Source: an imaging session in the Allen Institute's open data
# One picture in eight, and the aftermath of a fidget: when VIP cells come alive in a resting mouse

VIP interneurons in visual cortex are often described as a broadcast system, switched on together by running, arousal or surprise. In this mouse, which sat almost still for 75 minutes, they were much more particular. Most familiar pictures kept them nearly silent, but one picture of the eight did not, and 29 of 32 cells in primary visual cortex were most active during that same picture. Arousal went with a rise in activity whose size depended on what was on the screen. Different areas could burst separately. And in two lateral areas the cells often became active for several seconds after a fidget, while the pupil was shrinking, but rarely if the eye had stayed turned to one side.

## The cells and the experiment

VIP cells, named for the vasoactive intestinal peptide they contain, are inhibitory neurons concentrated in the upper layers of cortex. Their main targets are somatostatin (SST) interneurons, which inhibit the dendrites of pyramidal cells. Active VIP cells can therefore free pyramidal cells from inhibition. SST cells inhibit VIP cells in return, so the two act like the ends of a seesaw. Other work shows that high-contrast patterns drive SST cells and suppress VIP cells, whereas faint patterns can drive VIP cells (Millman et al., 2020, eLife).

The mouse was a six-month-old female whose VIP cells made the calcium indicator GCaMP6f. Four areas were imaged at once, about 11 times a second, each at two depths between 117 and 241 µm. There were 32 cells in primary visual cortex (V1), 36 in the lateromedial area (LM), 24 in the neighbouring anterolateral area (AL) and 32 in the anteromedial area (AM). These 124 exclude 14 likely duplicates seen at both depths, and a few may be branches rather than cell bodies.

She had been trained to report changes of picture and had met these eight natural scenes in 40 earlier sessions. On this day she only watched, without reward. For an hour, a picture flashed for 0.25 s every 0.75 s. It changed 352 times, and 200 flashes were left out. Five minutes of grey screen came before and after, and ten showings of a 30 s film ended the session. Her head was fixed above a wheel, on which she moved forward faster than 2 cm/s for only about 1% of the time.

Activity below is the percentage rise in fluorescence above a cell's usual level during the flashes, with the surrounding glow subtracted. The cells were dim, so comparisons are more trustworthy than absolute sizes. All measurements come from this one session. No SST or pyramidal cells were recorded, so the mechanisms are inferences.

## Familiar pictures hold the cells down

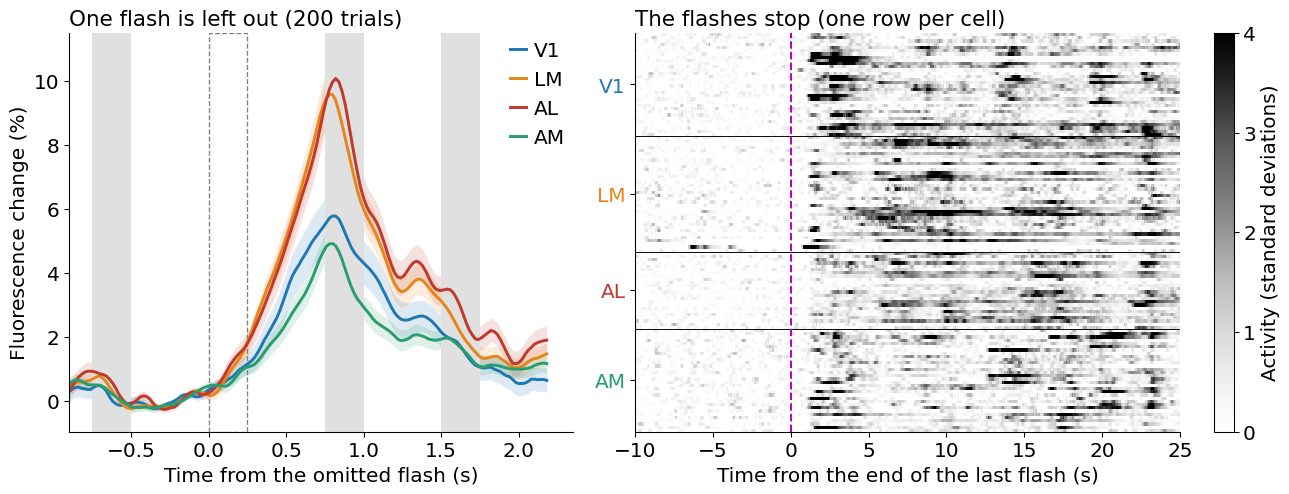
*Left: mean activity around an omitted flash (dashed box); grey bars are real flashes. Right: every cell at the end of the hour of flashes.*

The cells showed the behaviour already known for familiar pictures (Garrett et al., 2020, eLife). Of the 124, 108 were more active on the grey screen than during the adjacent minutes of flashes. When a flash was omitted, 107 cells ramped up, reaching on average 10% in LM and AL, 6% in V1 and 5% in AM. The next flash turned the ramp around within about a tenth of a second. Changes of picture, which had earned water in training, drew an extra response from only one cell, and it lacked a clear cell body.

No area detectably led the others. All four reached half their peak 0.45 to 0.49 s after the flash was due. Most strongly responding cells did so between 0.35 and 0.53 s, in an order that repeated only weakly between sets of trials.

When the flashes ended for good, the population rose 1.2 s after the last picture vanished, and reached about 23%. The pupil did not widen markedly until 4.3 s, and the wheel stayed still for nearly half a minute. Activity averaged 20% in the first minute and roughly half that over the next four. This happened only once, but it suggests that the omission ramp is the beginning of a return to the cells' active resting state. Electrical recordings in the same task likewise found that cortical ramps run straight through the moment of omission (Nitzan and Buzsáki, 2025, Science Advances).

## Nearly all V1 cells favour the same picture

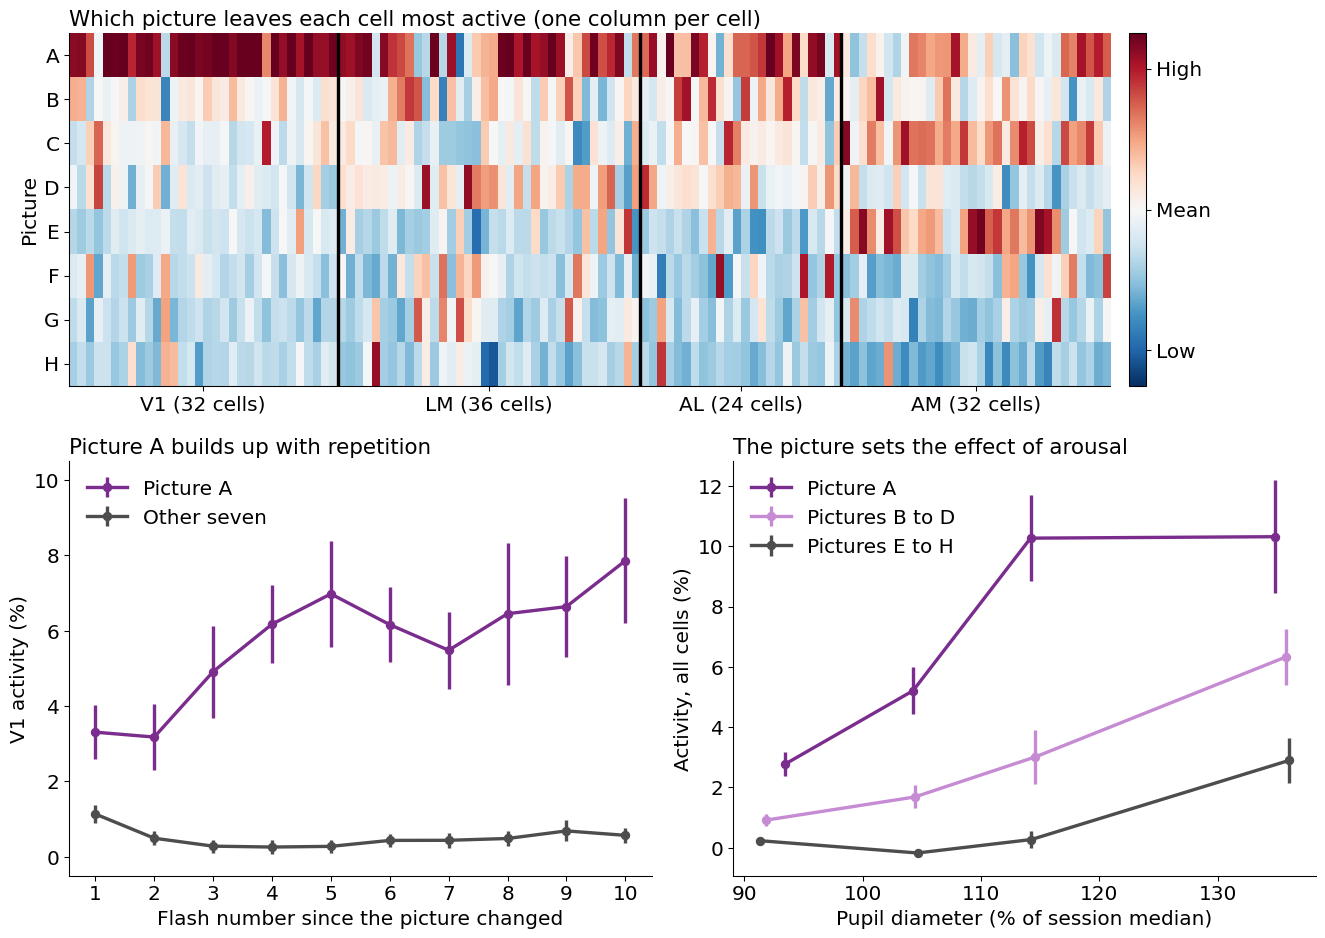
*Top: each cell's relative activity during the eight pictures, lettered by overall effect. Bottom: activity against repetition and against pupil size, with standard errors.*

Suppression was far from uniform. Activity depended on the picture in 108 cells, and neighbours largely agreed. During one scene, here called picture A, V1 cells averaged 6.4%, against 0.5% for the other seven. It was the best picture for 29 of the 32 V1 cells, an agreement never reached in 2,000 shuffles of the picture labels. It was best for 28 cells in the first half hour, 27 in the second, and 30 when the mouse was entirely still. Picture A was showing 12% of the time, yet it accounted for 32 of the 58 V1 bursts that rose above 15% outside omissions.

The lateral areas leaned the same way, with 23 of 36 LM cells and 13 of 24 AL cells preferring A. AM had no single favourite. Four of its cells preferred A, eleven C and eleven E, but the margins were often narrow, and each of these pictures raised the AM population to about 2%, compared with 0.2% for the three most suppressive ones. Picture E stood out because it did almost nothing in the other areas.

The film also divided the areas. Fifty-four cells followed it reliably across showings. AL cells were nearly silent for most of it and came on from about 21 to 27 s, whereas AM cells had their main peak near 5 s.

One possible explanation is that neighbouring VIP cells share a pool of inhibition, which reflects how strongly a scene drives their patch of the visual map. Picture A may be smooth or faint in the region seen by the V1, LM and AL patches, and the AM patch may look elsewhere. This is a guess, because neither the pictures nor the cells' receptive fields were available. The difference could belong to position in the visual field as easily as to the areas themselves.

## The favoured picture grows stronger as it repeats

Visual responses usually shrink with repetition. During picture A, V1 cells did the reverse. They averaged 3.1% over the first two flashes and 6.8% over the fourth to tenth, and they rose in 34 of 44 runs of that picture. Firing estimated from the calcium signal also doubled, so the growth was not simply fluorescence piling up. LM cells rose less, from 3.8 to 5.8%, and the trends in AL and AM were uncertain.

The climb took about three seconds, but the fall was quick. When another picture replaced A, V1 activity dropped halfway to its new level in 0.5 s, before the second flash arrived.

Slow release and fast shutdown would follow if the inhibition left by the previous picture took seconds to fade, or if the inhibition recruited by A tired with use. Weak inhibition may not be the whole story, however. Late in a run, each flash of A nudged V1 cells upward by 0.7 percentage points, whereas other pictures pushed them down by 0.5. In LM, AL and AM, even A pushed them down. V1 cells may therefore receive some real excitation from this picture, as they do from faint gratings.

## The picture sets how much arousal adds

A wide pupil, the usual sign of arousal, went with more activity in 84 cells and consistently with less in only two or three. The size of the effect depended on the scene. Between a pupil below its median width and one more than 20% above it, the population gained 7.5 percentage points during picture A, 5.3 during pictures B to D, and 2.7 during E to H. The gap between the extremes was 4.8 points, with a wide 95% interval of 0.5 to 9.0.

V1 showed the sharpest contrast. During A, its cells went from 4.9% with a narrow pupil to 11.2% with a wide one. During the four most suppressive pictures, they went only from 0.1 to 0.4%. An aroused mouse looking at those pictures had far quieter V1 VIP cells than a calm mouse looking at A. LM, AL and AM cells gained 2 to 5 points even then.

Much of this arousal came with movement: about 70% of the wide-pupil flashes fell within five seconds of the wheel turning. With the wheel still, the gains were smaller but still depended on the picture. The population gained about 3 points during A, with V1 gaining only 1 to 2, and no area gained anything during E to H.

VIP cells are known to be excited by acetylcholine, which rises with arousal and movement. That drive may yield many spikes only where visual inhibition has left the cells close to firing. The effect resembled a multiplication, since estimated firing was roughly five to eight times higher with a wide pupil in all three groups of pictures. Omissions did not follow this rule. The size of the omission response did not track the pupil (rank correlation 0.01) and did not depend detectably on the preceding picture.

## LM and AL burst together, while V1 and AM can go alone

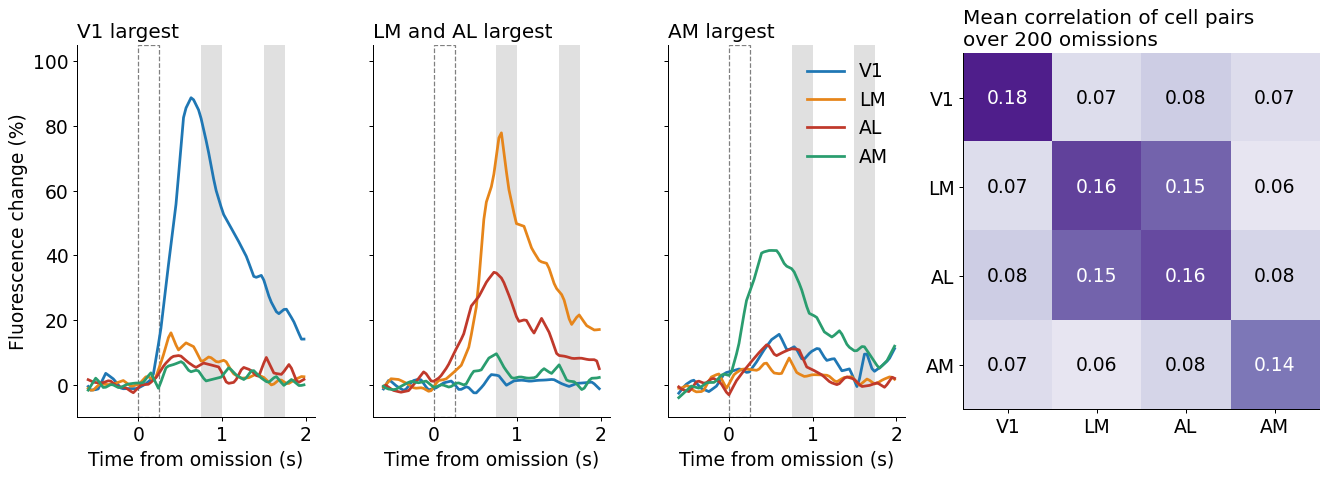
*Three single omissions, chosen as extreme cases, and the similarity of cell pairs over all omissions.*

The smooth average ramp hides very uneven trials. On 60 of the 200 omissions, no area rose beyond the range seen with ordinary flashes. On only 20 did all four. In V1, the largest tenth of the trials supplied 58% of the summed response. Averaged over the response, one omission raised V1 cells by 81% and every other area by less than 10%. Another raised LM by 57% and AL by 29% and left V1 at 1%.

Two cells in the same area had correlations of 0.14 to 0.18 across omissions. Cells in different areas had about half that, 0.06 to 0.08. The exception was LM with AL, at 0.15: cells on either side of that border were as alike as cells within one area. The whole LM and AL populations had a rank correlation of 0.69, against 0.39 to 0.52 for other pairs of areas.

The pairing persisted during ordinary flashes after allowing for picture, pupil, gaze, wheel movement and brain motion. It was also present on the grey screen, where the two populations correlated at 0.83 to 0.85. It therefore does not need a stimulus.

Earlier work found that VIP cells in V1 and LM share signals during omissions (Najafi et al., 2025, iScience). The positive correlations here agree, but a large part of each burst is regional. The seesaw could produce this. Once a few VIP cells escape, they would silence nearby SST cells and so free their neighbours, turning a small local advantage into a burst. LM and AL may tip together because they share inputs, or simply because the two imaged patches lie close together.

## LM and AL burst after a fidget, unless the eye stays aside

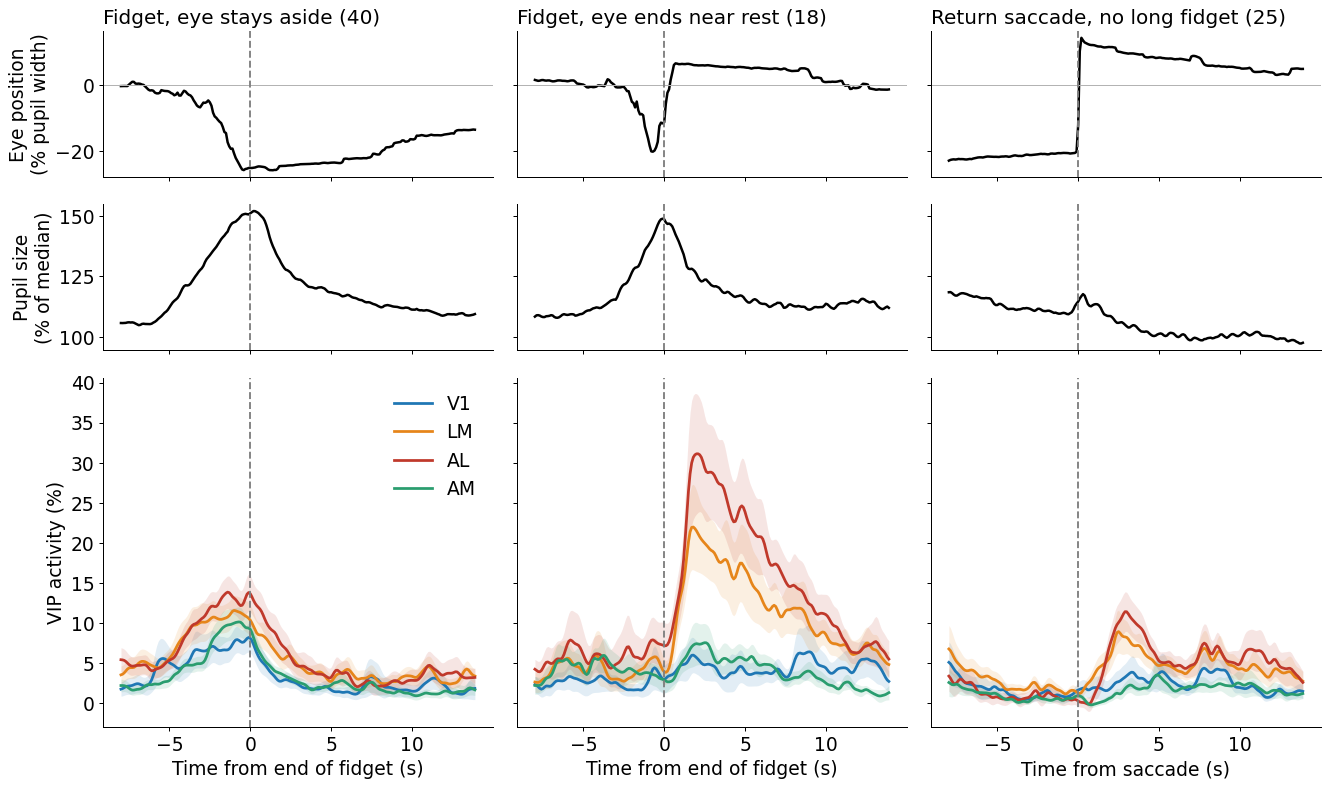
*Eye position, pupil size and VIP activity around three kinds of movement. Zero eye position is the usual resting direction. Shading shows standard errors.*

Although the mouse hardly ran, she rocked the wheel in 58 fidgets longer than a second, typically lasting 3.4 s. The pupil widened to about one and a half times its median, and the eye usually swung to one side. Forty fidgets ended with the eye still aside. In these, VIP cells behaved as expected: all four areas rose during the movement, to between 7 and 12%, and subsided afterwards.

The other 18 ended with the eye near or just past its resting direction, and 15 of them closed with a saccade, a rapid jump of the eye, back that way. Here the cells were relatively quiet during the movement, and LM and AL surged after it. From 1.5 to 5 s after the wheel stopped, AL averaged 27%, against 5% after the first kind of fidget. LM averaged 19% against 4%. V1 and AM showed much smaller, uncertain differences. The AL burst peaked at about 2 s and stayed above half height until about 6 s. Its mean exceeded 15% after 12 of these 18 fidgets, but after only 2 of the other 40.

Pupil size cannot explain this difference. It peaked at 152% and 149% of its median in the two kinds of fidget and was falling during the burst. The brain image was no less steady afterwards, and the difference survived allowing for the picture and matching the fidgets for length. A few large bursts on the grey screen and during the film lift the averages; during the flashes alone, AL averaged about 19% against 3%, and LM about 11% against 3%. The difference was clearer in the second half of the session than in the first.

Because the two kinds of fidget were noticed in the data, a separate set of events matters. On 25 other occasions the eye jumped in the return direction outside any long fidget, though usually with a brief twitch of the wheel. AL cells rose after 22 of them, from 0.9 to 8.6% on average, compared with 3.3% at random times. LM cells rose from 1.9 to 6.7%. V1 cells did not rise reliably, and the pupil narrowed after a brief widening.

The saccade itself was not required, however. After 22 wheel twitches with no saccade, which widened the pupil, AL cells rose by a similar amount, from about 3 to 8%, although LM rose little. Large bursts also followed some fidgets in which the eye never left its resting direction. Yet AL also rose after all six return saccades that left the wheel still.

The cause is open. The thalamic pulvinar sends V1 a signal specific to saccade direction (Miura and Scanziani, 2022, Nature), but a burst that takes more than a second to develop, and can occur without a saccade, is no simple copy of the eye command. Saccades in head-fixed mice accompany attempted head turns (Zahler et al., 2021, eLife), so an eye held aside may mark a continuing effort, and the burst may come as the body settles. Alternatively, a sideways gaze may bring a more suppressive part of the scene onto these patches, masking a drive that follows any movement.

## A few cells run against the crowd

One AL cell, 241 µm deep, behaved as the mirror image of the rest. Its brightness above background nearly doubled in the first two minutes of flashes, while the population fell silent. It was the only cell that omissions significantly suppressed. An AM cell also brightened by about half when the flashes began and had no omission ramp. Both faded over the hour, probably as they left focus. One LM cell gained nothing from the final grey screen, then became 3.6 times brighter in the first minute of the film. VIP cells comprise several molecular types, and these rare cells may belong to types with more visual excitation or less SST inhibition. Nothing here identifies them.

One apparent surprise was probably optical. The cells most active on the first grey screen were largely different from those most active on the last. But their gains and losses closely followed changes in resting brightness (rank correlation 0.77), as expected if cells were drifting into and out of focus. The session therefore cannot show whether the hour changed which cells take part. The comparisons among pictures, omissions and eye movements are much less exposed, because those events were interleaved throughout.

## What this suggests about the circuit

In this resting, experienced mouse, VIP cells acted as regional groups that were active on a blank screen and held down by most familiar scenes. They came alive during a gap in the flashes, during a particular picture, with arousal and in the seconds after some small movements, each with different timing and in different places. If these cells free pyramidal dendrites as they do in other experiments, then a brain-wide rise in arousal would not disinhibit visual cortex evenly. It would act most in the patches that the current scene suppresses least.

